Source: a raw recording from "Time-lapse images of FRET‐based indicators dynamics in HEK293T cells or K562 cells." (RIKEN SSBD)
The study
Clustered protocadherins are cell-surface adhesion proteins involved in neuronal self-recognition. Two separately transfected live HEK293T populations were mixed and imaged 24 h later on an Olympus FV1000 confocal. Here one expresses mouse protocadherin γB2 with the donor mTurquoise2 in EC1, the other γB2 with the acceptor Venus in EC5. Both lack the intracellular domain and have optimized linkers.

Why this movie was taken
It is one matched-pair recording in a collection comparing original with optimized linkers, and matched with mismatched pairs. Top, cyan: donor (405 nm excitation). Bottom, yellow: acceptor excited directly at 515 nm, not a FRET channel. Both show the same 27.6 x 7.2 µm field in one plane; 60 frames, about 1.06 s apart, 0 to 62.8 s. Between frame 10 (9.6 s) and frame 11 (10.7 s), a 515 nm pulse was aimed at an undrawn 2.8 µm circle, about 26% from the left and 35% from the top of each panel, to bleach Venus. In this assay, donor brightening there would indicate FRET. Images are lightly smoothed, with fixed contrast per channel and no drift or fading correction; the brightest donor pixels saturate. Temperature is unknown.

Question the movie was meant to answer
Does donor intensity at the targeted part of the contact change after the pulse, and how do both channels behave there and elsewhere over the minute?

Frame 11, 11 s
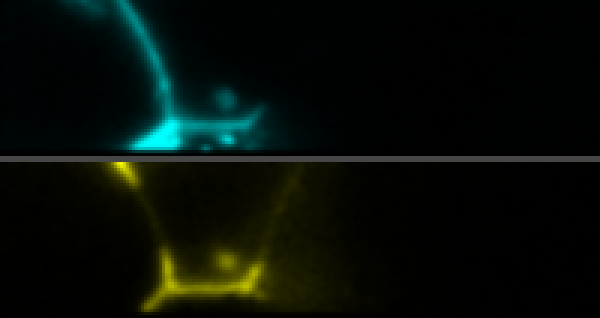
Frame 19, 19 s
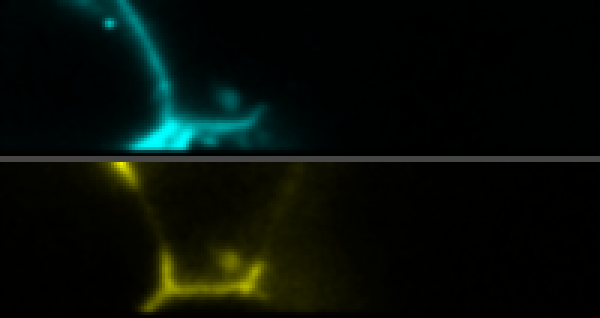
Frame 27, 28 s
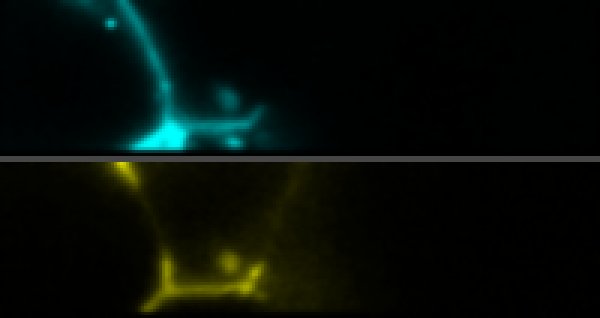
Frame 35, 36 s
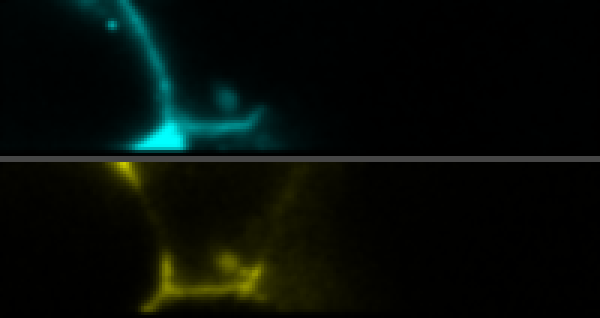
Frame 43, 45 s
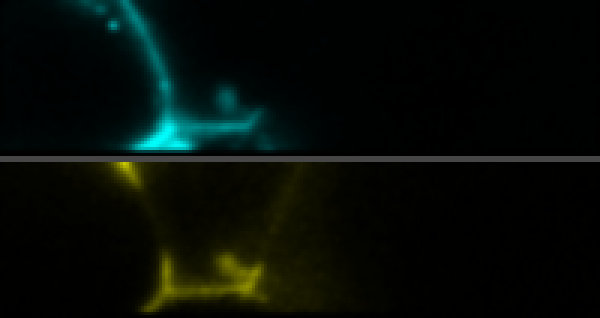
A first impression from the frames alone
Acceptor-side γB2 without its intracellular domain barely exchanges for 52 s. The gap keeps abrupt ends and its faint residual Venus fades rather than recovers. Free diffusion typical of membrane proteins would have blurred it. With the intracellular domain absent, cytoplasmic anchoring through that domain cannot be the cause, so extracellular trans and cis assembly, crowding or a light-made crosslink are left. Mismatched pairs in the collection keep sharp gaps too, which points away from the labelled trans partner as the sole trap and makes cis assembly or general contact crowding worth testing.

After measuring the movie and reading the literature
Bleached protocadherin patch stays dark for 52 seconds
In all six movies measured, a bleached patch of tagged protocadherin lacking its inner tail stayed mostly dark for about 50 seconds, including in the two movies where no binding to the labelled partner was detected; why the protein moves so little was not tested.

The tests that would identify a cause cannot be run on this dataset: it has no lower bleach dose, no inert membrane protein, no interface mutants and no clean free membrane. What follows separates the measurement from the mechanism.

Seen. In the main movie Venus on the targeted contact fell to about 12% and about 2% of the loss returned by frames 56-60 after correction against an unbleached contact. The residue dims at the acquisition-bleaching rate. Edge fits give D below 0.001 µm²/s, while simulated D of 0.003 to 0.1 is recovered. A dark gap persists in 6 of 6 movies, but near-zero recovery (2% or less) holds only in the 3 matched γB2 movies; two mismatched movies recovered 8% and the chimera 15%. Shape fits allow mobile fractions of 5-37% in four of the other five. In the main movie the upper edge broadened and the lower stub lost some signal, so slow local exchange is possible.

The donor rose in 4 of 4 matched and 0 of 2 mismatched movies, yet both mismatched gaps persisted. Detected trans binding to the labelled partner is thus not required. The reader's claim that it is not the sole trap is supported on two movies. Anchoring through the intracellular domain is excluded by the construct.

The reader's own refutation test came out partly against a contact-specific trap: one acceptor-cell edge with little donor was bleached and stayed dim, best-fit D = 0. It is one short stretch.

A new test looked only at shoulders that kept more than half their Venus. They were static (D 0.0004 or less) at 9 of 10 edges; one chimera edge moved (D 0.009). This weakens, without excluding, a crosslink made by the pulse.

Untested. Ectodomain self-assembly is the likeliest cause by analogy: γB4 lacking the same domain forms ordered arrays at HEK293 contacts (PMC11830823). Tail-less E-cadherin and LI-cadherin stay mobile in contacts, so crowding alone is less likely.

Could the processing create it? Smoothing (0.8 raw pixel) and 3x enlargement broaden edges by about 0.1 µm and cannot hold them still. Contrast is fixed and linear but 8-bit, and zero clipping could hide very weak signal; the measured gap lies above zero. A single plane could miss movement in depth. The traces average about 1.1 µm across the contact, and frames were binned. Saturation affects bright places in some other movies.

The source plots Venus over time but I found no mobility conclusion in its text. What is left as new is a live estimate of slow exchange for a tail-less clustered protocadherin; its cause is open.

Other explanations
1. Light-made crosslink by the full-power pulse (0.2). For: same dose in 6 of 6 movies; a low-donor edge is static too. Against: less-dosed shoulders equally static at 9 of 10 edges; a little off-contact signal in the circle returned in 4 of 5 regions measured (0.10-0.28; 0.00 in one). Not excluded: dose was never varied, and shoulders still got light.
2. Generic crowding or slow diffusion at contacts (0.2). For: gaps occur for all pair types and at the low-donor edge. Against: LI-cadherin in HEK293 contacts has D = 0.124 µm²/s; tail-less E-cadherin is only about 30% immobile. Other proteins, other laboratories.
3. Trans binding to the labelled partner as sole trap (0.05). Against: 2 of 2 mismatched gaps persist without donor brightening. A small contribution remains possible: recovery 0-2% in 3 matched γB2 against 8% in 2 mismatched, but the matched chimera recovered most (15%), which goes against it.
4. Small reservoir or confined geometry (0.1). It may matter at short stubs and the low-donor edge; other4 and other2 have long bright contacts next to the gap and still barely move.
5. Artefact of display, drift or fading as the source of the gap (under 0.05): checked, see full report.

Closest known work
Nearest: PMC11830823 (opened at passages). γB4 without its intracellular domain makes ordered zigzag arrays at HEK293 contacts, full length does not. Same: clustered γB protocadherin, tail removed, HEK cells. Differs: fixed electron tomography, other isoform, no mobility data found. What is left as new: a live mobility estimate for a tail-less clustered protocadherin, and its persistence without detected labelled-partner binding.
PMC3478510 (opened): LI-cadherin FRAP in HEK293 contacts, D = 0.124 µm²/s. Same assay and cell type, opposite result.
PMC4728362 (opened): tail-less E-cadherin, immobile fraction falls to about 30%. Same kind of deletion, opposite result.
PMC8901172 (opened at passages): cis/trans zipper model; no FRAP found.
PMC8593154 (opened): source of the data.
PMC10544333, PMC4660814, PMC3847041 (searched inside for FRAP, no match).
Fernandez-Monreal 2009, cited by the source, not opened.

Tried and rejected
- Recovery hidden by fading: rejected, about 2% after correction.
- Method blind to blurring: rejected, synthetic D values recovered.
- Display scaling or one bad frame: rejected.
- other7 edge (D 0.02, or 0.009 in the shoulder fit): counted as an exception; a patch appears beside the contact there, so diffusion is not certain.
- First reference in the main movie (3 path points) replaced by the horizontal contact.
- Low-donor edge in other5: suggestive only; one short, shallowly bleached stretch that could touch an unlabelled cell.
- Shoulder test: assumes a reflecting wall at the 50% level, and shoulders of 1.0-4.5 µm.
- Searches for clustered protocadherin FRAP found none; one search was refused.

